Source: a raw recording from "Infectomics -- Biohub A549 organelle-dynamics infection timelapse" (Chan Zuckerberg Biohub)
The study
Live A549 human lung adenocarcinoma cells carrying fluorescent organelle reporters are imaged in 3D over time on a combined label-free and light-sheet microscope, uninfected or infected with Zika or dengue virus. With this marker, the archive has uninfected and Zika (MOI 5) fields.

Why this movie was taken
It is one of 8 uninfected control fields (no virus or vehicle) in a systematic collection, not chosen for what it shows; fields of one well can overlap. Top panel, fluorescence: green, G3BP1 (cytosolic; gathers in stress granules); magenta, mCherry viral infection sensor. From general knowledge, not the record, such sensors are anchored in the endoplasmic reticulum and move into the nucleus once cut by the viral protease. Bottom panel: label-free phase of the same field, one plane. 100 frames, 10 min apart, from 15 to 31.5 h after the other wells were infected; 0.189 µm per pixel. Fluorescence is a projection that may not span the whole cell depth, shown with gamma 0.7 and fixed contrast; the brightest parts can saturate. Bleaching, drift and focus were not corrected.

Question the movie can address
Without virus, how do G3BP1, the sensor and the cells' appearance behave over this period, as a baseline for infected wells?

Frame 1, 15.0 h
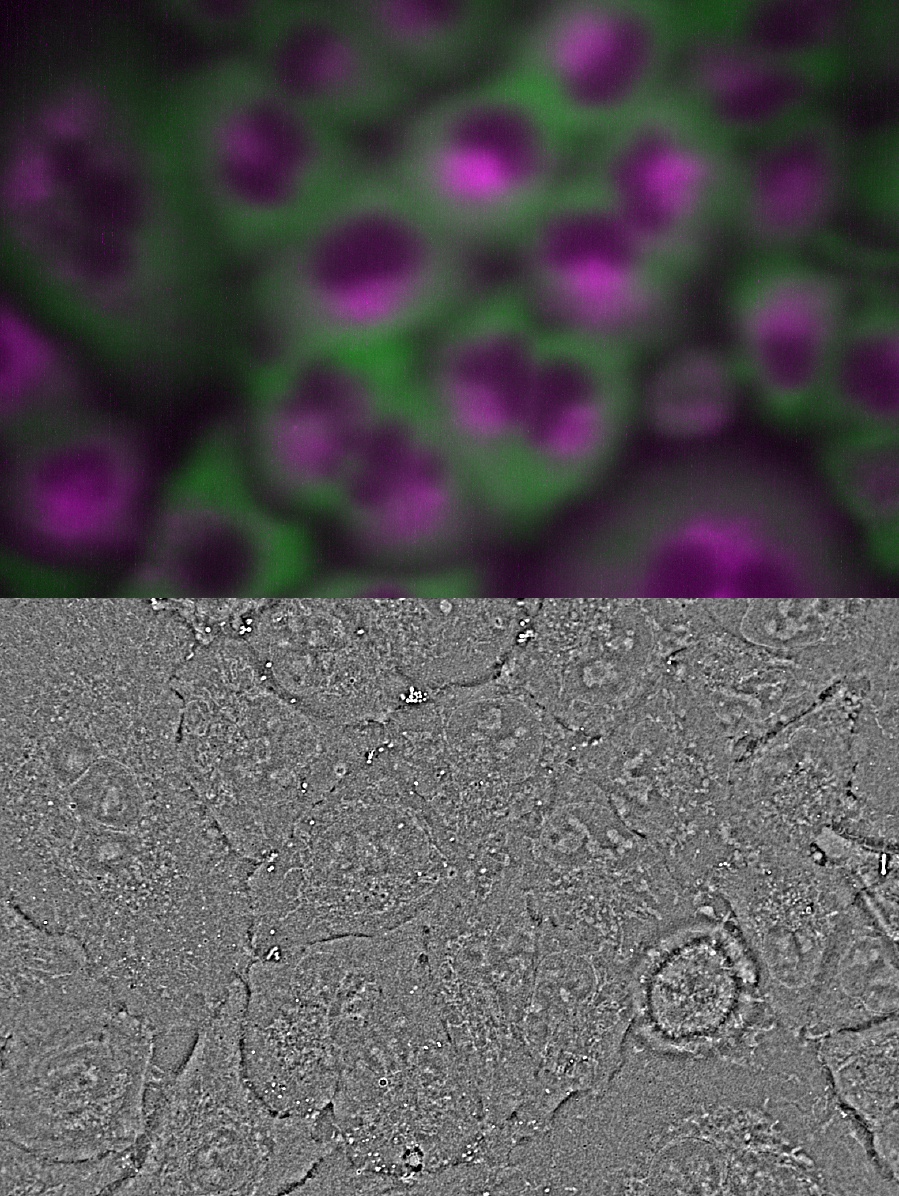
These A549 cells form a nearly continuous epithelial sheet, with each cell reporting on two antiviral-relevant systems. G3BP1 is an RNA-binding protein normally dispersed through the cytosol. When translation initiation stalls and untranslated mRNA accumulates, it can bind that RNA and condense into stress granules. The infection sensor is probably held on the ER, and a flavivirus protease would cut it free to enter the nucleus. With no virus here, the field tests how steady both readouts remain as cells grow, move, divide or die.

At 15 h the sheet looks unstressed. G3BP1 fills the cytoplasm smoothly and is excluded from nuclei, with no obvious granules, although blur could hide small ones. The sensor is concentrated in a cap on one side of most nuclei, as expected if ER is densest there. Its fainter signal over the nuclei may be ER above or below them, or some uncut sensor background, so nuclear signal alone cannot mean infection.

In phase, flat cells show nucleoli, granular cytoplasm and close contacts. Some cells appear to hold two nuclei, and one very large cell at the left has several of unequal size, suggesting earlier failed divisions. One cell has rounded up, with weak signal from both reporters; it could be entering mitosis or dying, and later frames may tell which.

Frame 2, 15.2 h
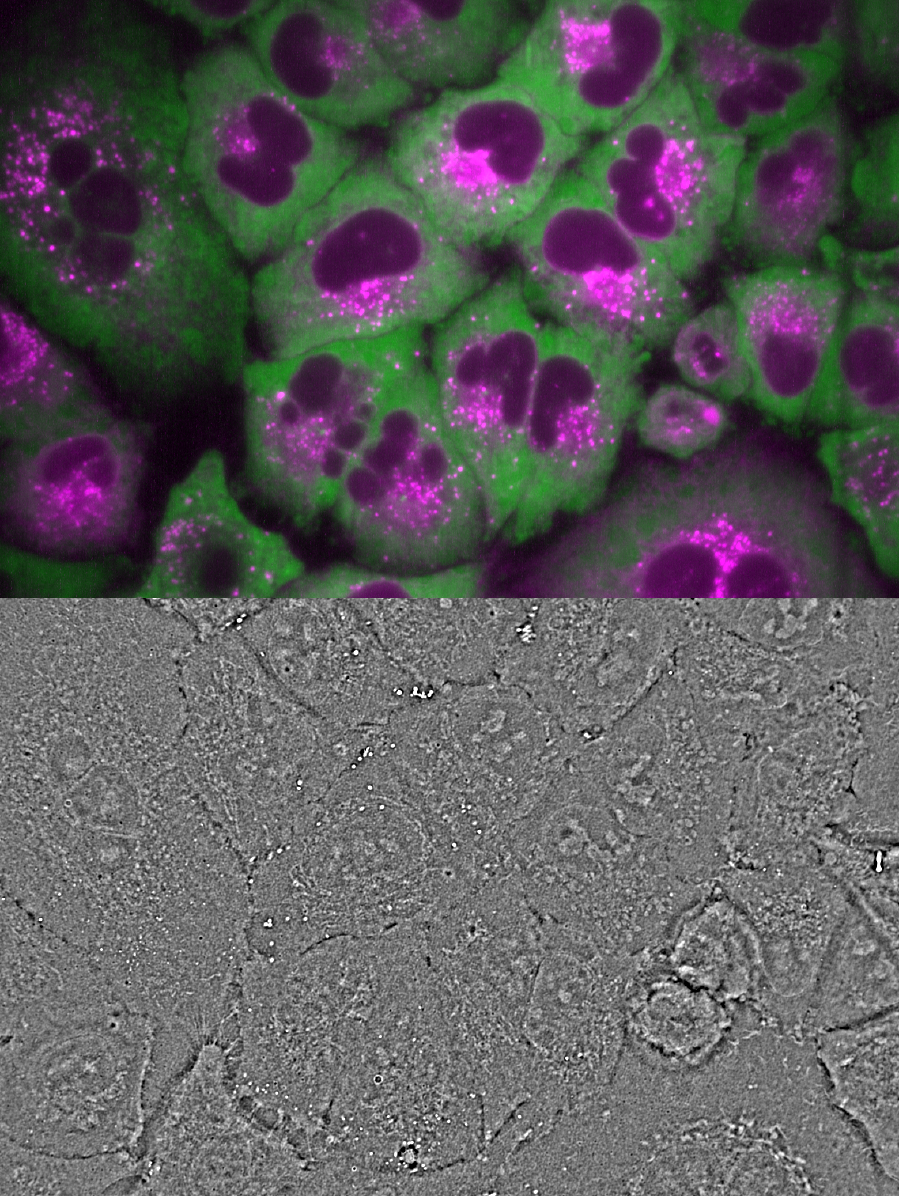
The rounded cell was in mitosis, not dying: within ten minutes it has split into two small daughters, which sit side by side and are still rounded in phase. G3BP1 is diffuse in both. One already shows a small, dark, irregular nuclear area, probably where the envelope is re-forming around its chromosomes.

The rest of the sheet is essentially unchanged, but fluorescence is now in focus, so the new detail is not new biology. G3BP1 is smooth throughout the cytoplasm, with no stress granules, strengthening the unstressed baseline. The sensor cap resolves into bright puncta clustered beside the nucleus, plus a thin rim around some nuclei. That corrects my reading of the cap as simply dense ER: the rim fits ER and nuclear envelope, while the puncta are probably lysosomes or Golgi-related vesicles, since mCherry resists lysosomal degradation. Nuclei carry a faint, even sensor signal without virus, probably some uncut or free reporter. Many are lobed or fragmented, supporting earlier faulty divisions.

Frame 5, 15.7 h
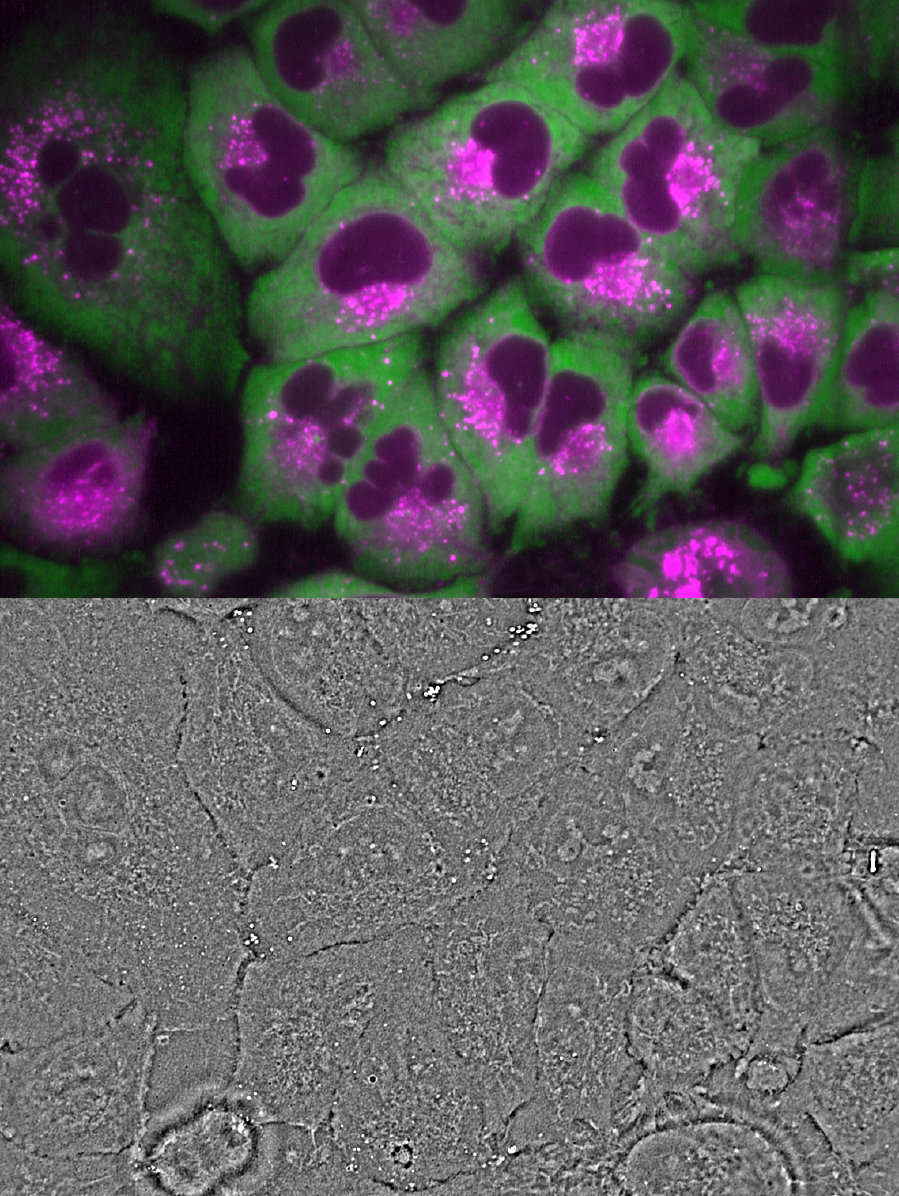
The two daughters are leaving mitosis while two other cells round up. Within half an hour, each daughter rebuilds a smooth nucleus that excludes G3BP1, gathers its sensor puncta beside it and spreads back into the sheet. That clustering fits microtubules regrowing from the centrosome and collecting lysosomes or Golgi.

The small cell at the lower left rounds within ten minutes and by 15.7 h is elongated, with a hint of a waist in phase, so it is probably starting to divide. The very large binucleate cell at the bottom retracts more slowly. Its nuclear outlines vanish by 15.5 h and its puncta clump centrally, suggesting envelope breakdown and entry into mitosis, though early death is not excluded.

G3BP1 stays diffuse through all this. The new G3BP1-rich blob near the daughters, about 6 µm across, lies at a cell border and is probably a bleb or retracting fragment rather than a stress granule. Mitosis thus redistributes the sensor without virus.

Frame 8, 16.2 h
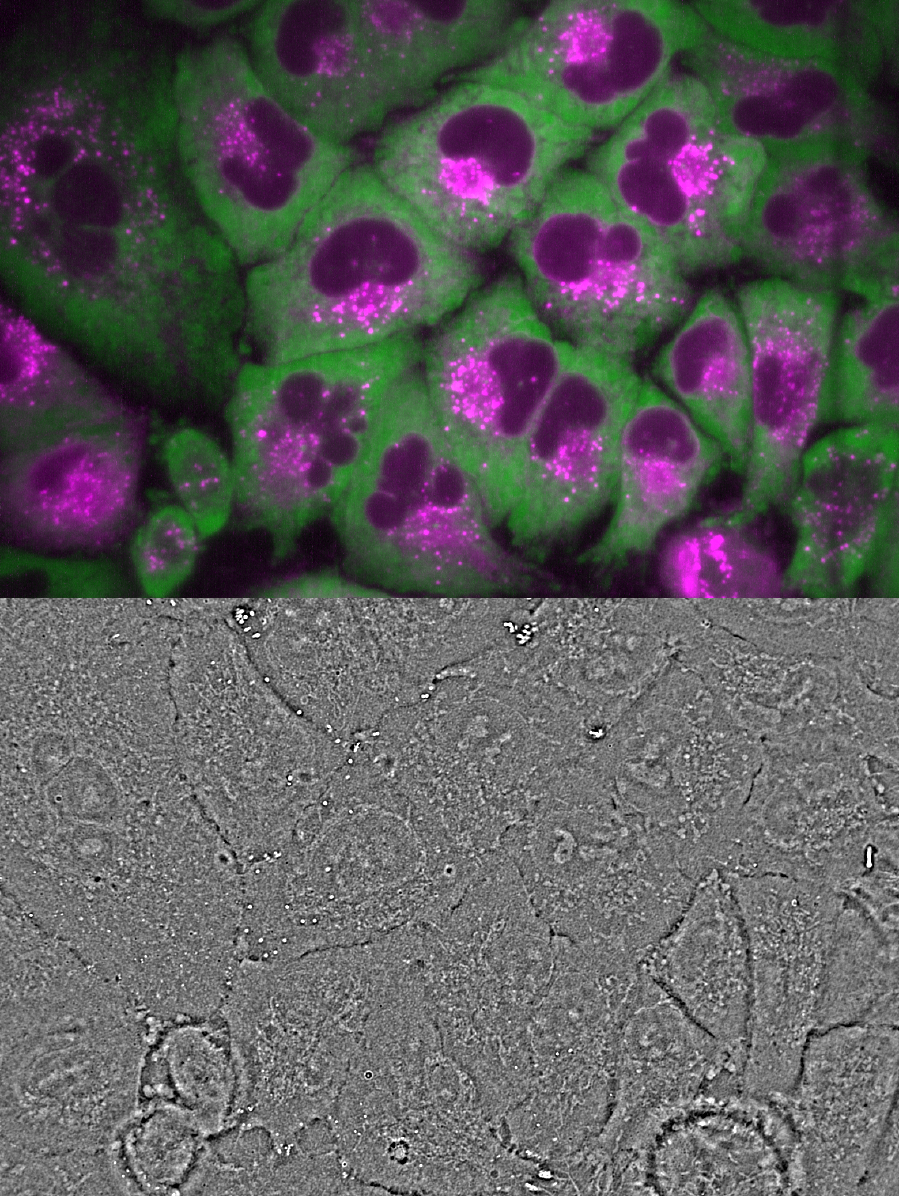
The small rounded cell completes its division, confirming mitosis: between 15.7 and 15.8 h its waist closes to give two daughters, which share out G3BP1 and sensor puncta and begin flattening by 16.2 h. The earlier pair is further into G1. They keep spreading and elongating, and the lower daughter's nucleus grows rounder as its tight sensor cluster loosens, probably as the nucleus imports protein and the interphase microtubule layout returns.

The very large cell at the bottom has rounded further without dividing. Its sensor puncta pack into bright clumps beside a darker zone that may hold chromosomes. A slow mitosis with extra DNA is plausible, but death is still possible.

The G3BP1-rich blob breaks up by 15.8 h and then disappears, supporting a bleb or retracting fragment. In a neighbouring interphase cell, a bean-shaped nucleus becomes clearly bilobed within half an hour. Either deformation or rotation could explain this, so I relied too much on lobing as evidence of faulty divisions. G3BP1 stays diffuse.

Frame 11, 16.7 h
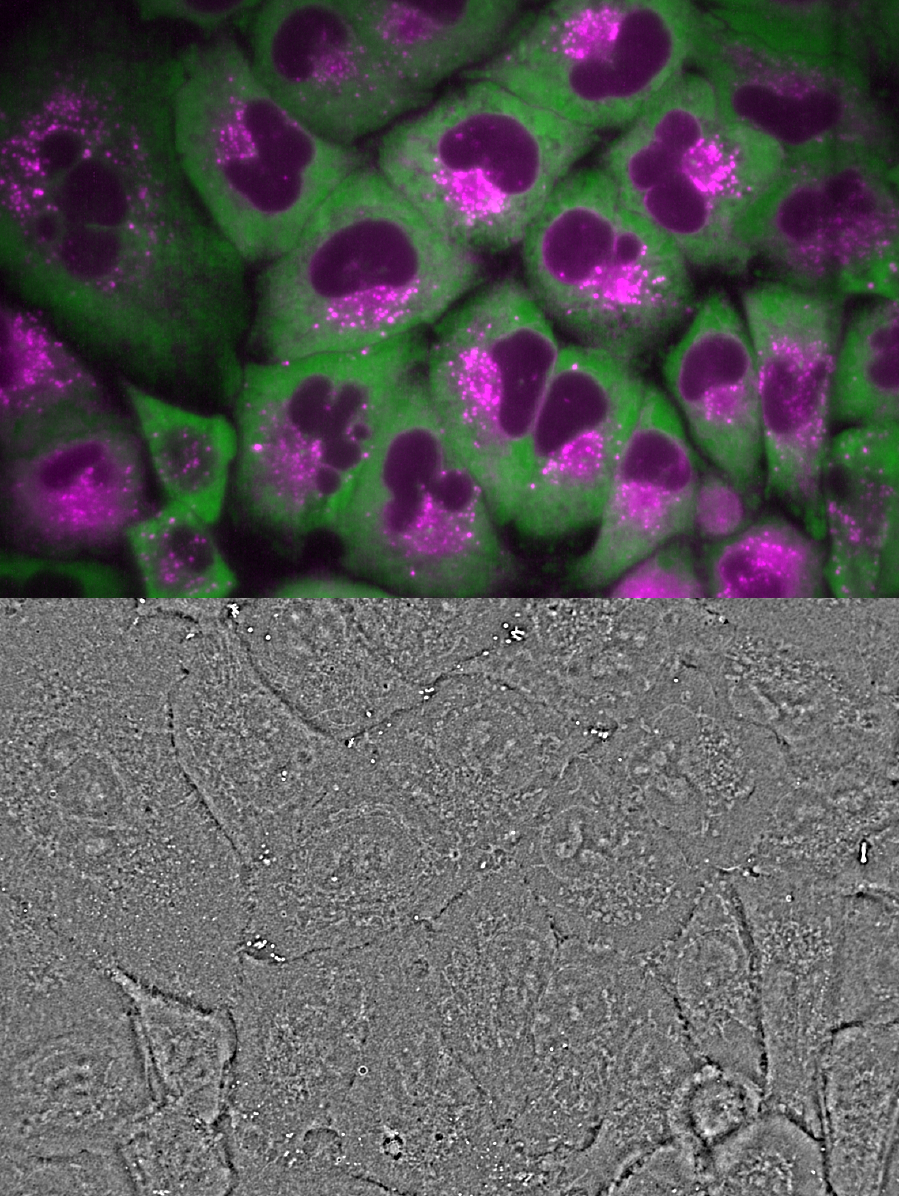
The very large cell at the bottom divides, which favours a slow mitosis over death. By 16.3 h it has split abruptly into two bodies with heavily blebbing edges, and by 16.5 h each is smoothing and settling against its neighbours. Blebbing at this stage fits high actomyosin tension during cytokinesis, relaxing afterwards. By 16.7 h the daughter lying fully in view excludes sensor from a dark nuclear area and gathers puncta around it, so its envelope has probably re-formed.

A third, small round body, about 9 µm across, now sits between the daughters and the sheet. It carries smooth sensor signal without obvious puncta or a nucleus. It could be a small third daughter from a multipolar division, still rounded and mostly out of the imaged depth, or a pinched-off cytoplasmic fragment.

The smaller newborn pair flattens from spheres into angular cells within about twenty minutes, re-attaching to the substrate as nuclei become visible. G3BP1 remains diffuse, so even this turbulent division produces no evident stress granules.

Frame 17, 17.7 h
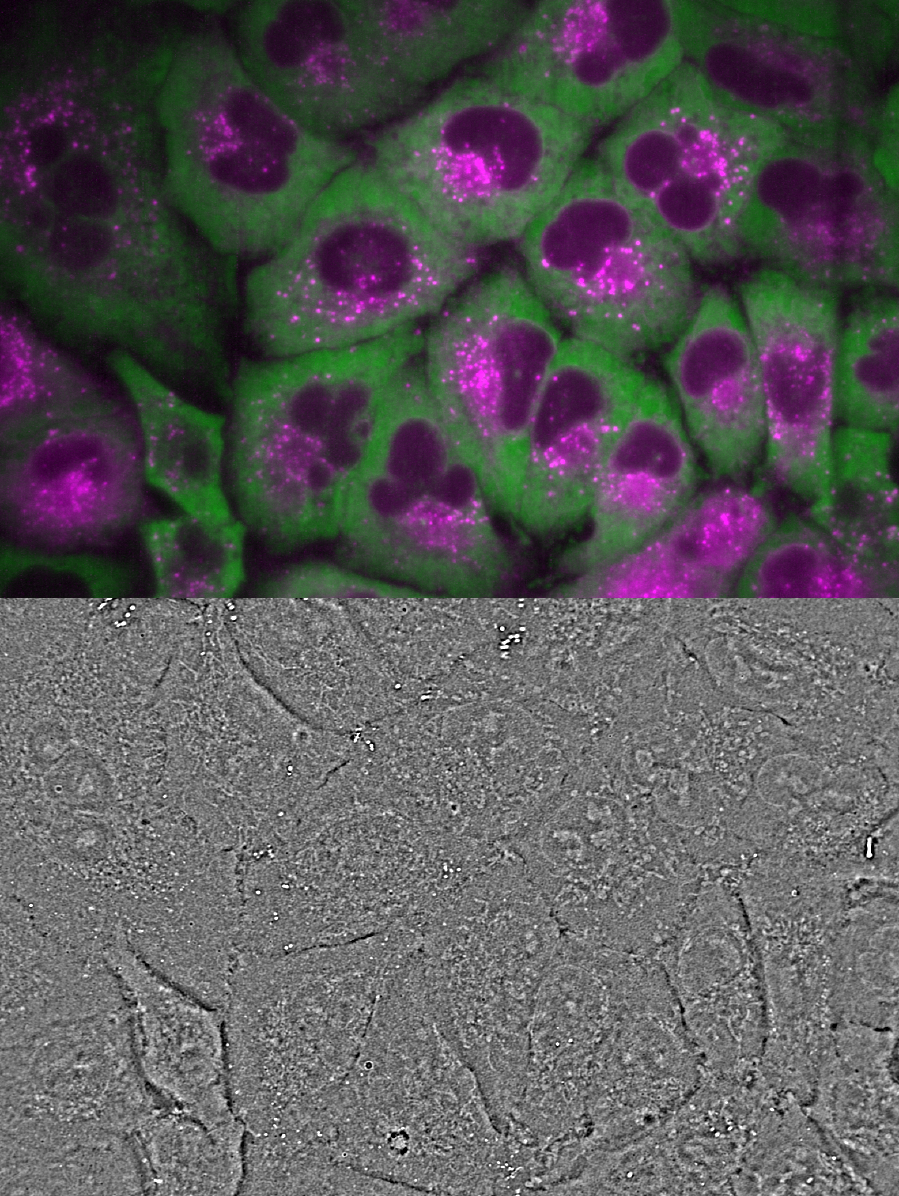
The small round body proves to be a cell. It widens to roughly 13 µm by 17.0 h, when a dark, nucleus-like area and sensor puncta appear inside it, then spreads and elongates by 17.7 h. Its larger sister likewise flattens into the sheet. A three-way division of the giant cell now seems likely, as multipolar spindles often produce in cells with extra centrosomes, although the chromosomes were not seen. At 17.7 h the small cell appears continuous with the partly visible daughter; it may be overlapping it or fusing back through failed cytokinesis.

In interphase cells, nuclear lobes shift within tens of minutes. One small lobe merges into its nucleus's outline, and a three-lobed nucleus repeatedly changes contour, supporting deformation or rotation. Sensor puncta spread and regroup alongside, probably through microtubule transport. G3BP1 stays diffuse, and nuclei remain darker than the surrounding sensor signal.

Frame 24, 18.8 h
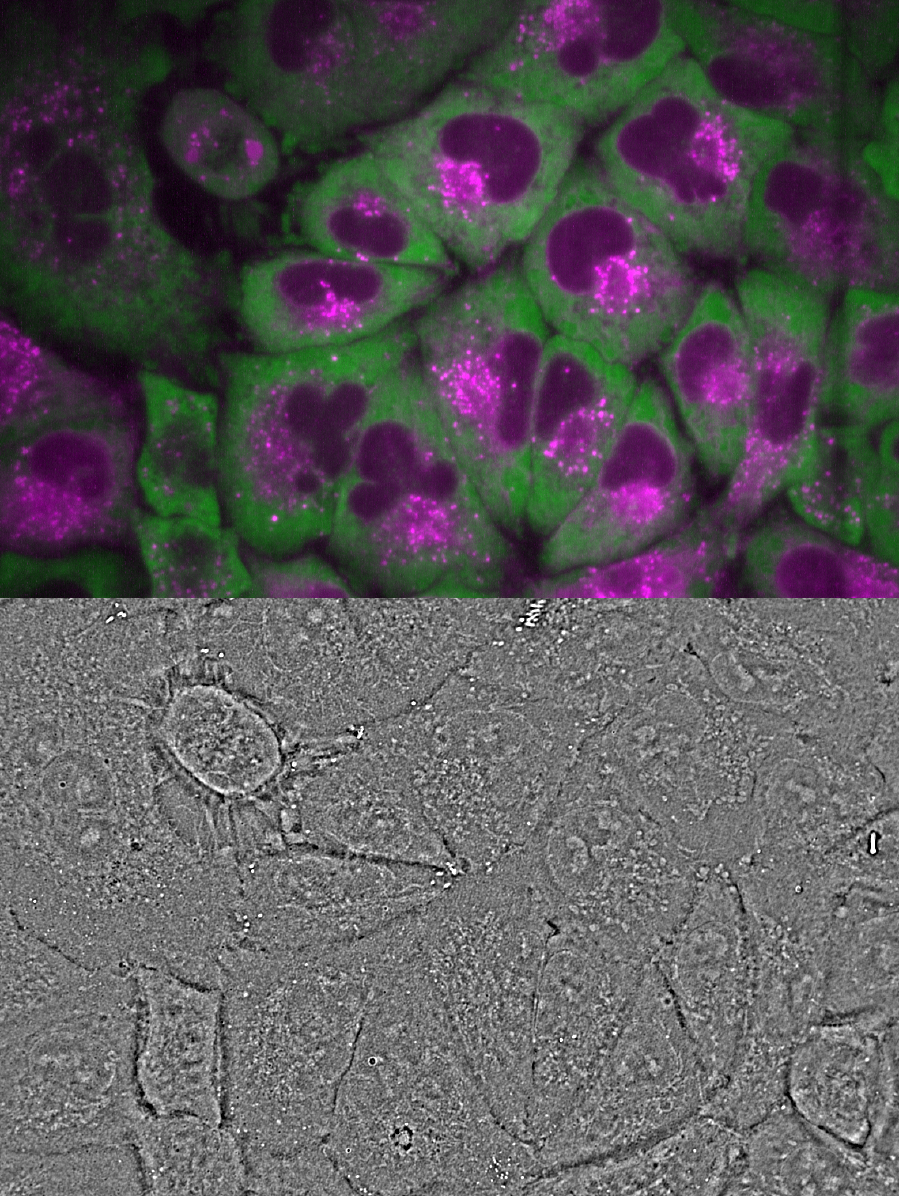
Two neighbouring interphase cells enter mitosis about 50 minutes apart, and the first shows the whole sequence. By 17.8 h its nuclear outline has gone and G3BP1 has flooded the nuclear space, leaving only irregular dark patches, probably condensed chromosomes. By 18.0 h it has rounded up inside a halo of thin retraction fibres, which mark old adhesion sites and can guide re-spreading. Two daughters are present by 18.3 h, with compact nuclei that already exclude G3BP1, and they flatten and enlarge through 18.8 h.

The cell above and to their left loses its nuclear outline by 18.7 h and is round by 18.8 h. Its sensor puncta lie in two groups on opposite sides of a dark central zone, as expected if vesicles gather at the spindle poles around a metaphase plate.

The daughters' new nuclei regain a faint sensor signal, probably by re-importing a free pool. Nuclear sensor therefore changes through mitosis without any virus. G3BP1 forms no visible granules.

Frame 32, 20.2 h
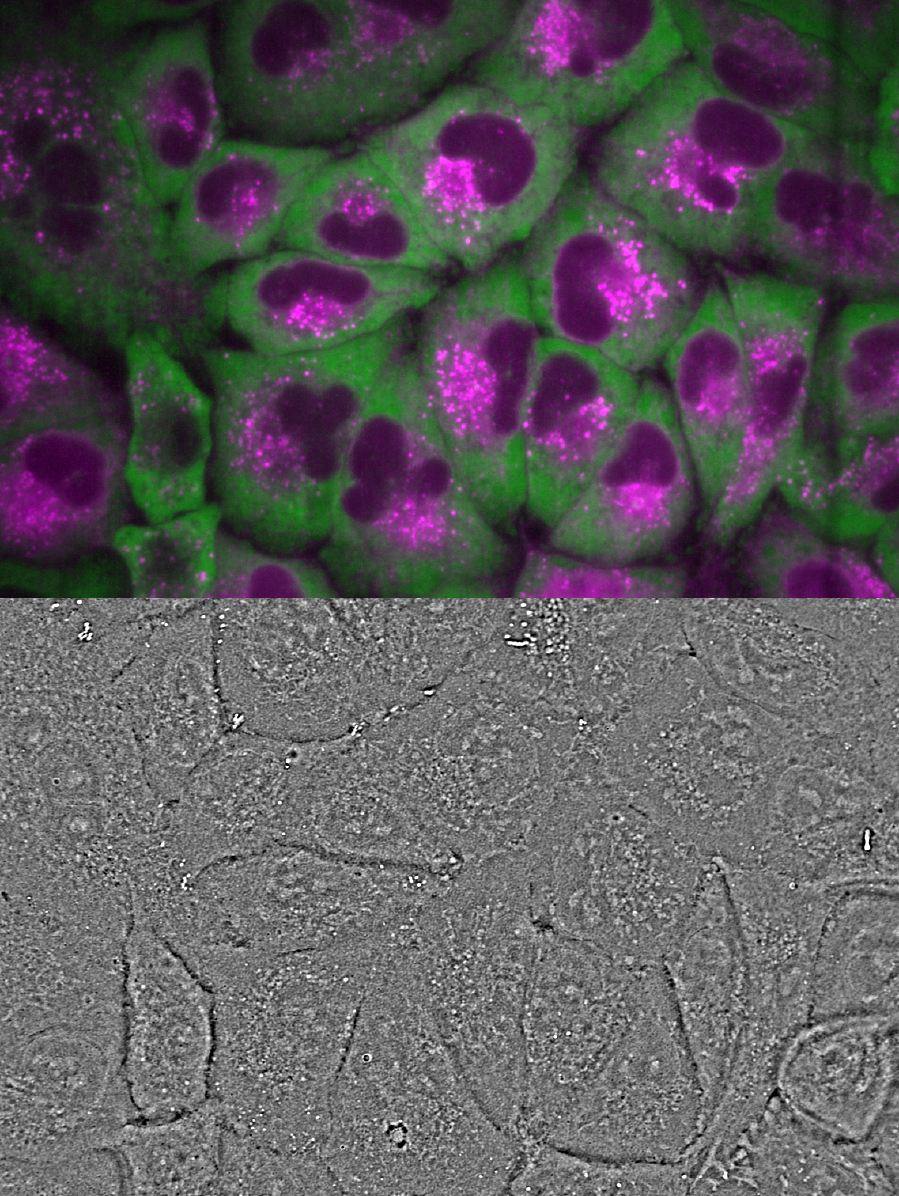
The cell with sensor puncta at two poles completes mitosis, supporting the metaphase reading. It is still round at 19.0 h and is pinched into two blebbing bodies at 19.2 h, roughly half an hour after its nuclear outline was lost. By 19.3 h the daughters lie toward opposite ends of the mother's long axis, and both already have nuclei that exclude G3BP1. Each inherits puncta, which gather beside or over its nucleus.

Re-spreading is slower. By 19.5 h the daughters are angular, and by 20.2 h they have filled the gap left by rounding and their outlines have largely faded in phase, as adhesions and cell contacts are probably rebuilt. The neighbouring pair, born earlier, also keeps widening.

In interphase cells, one nearly round nucleus elongates and becomes indented beside its sensor cluster. The three-lobed nucleus shifts to one large body with a small lobe. Force from the perinuclear cytoskeleton could do this, though rotation remains possible. G3BP1 forms no evident granules, and the sensor shows no sustained nuclear accumulation.

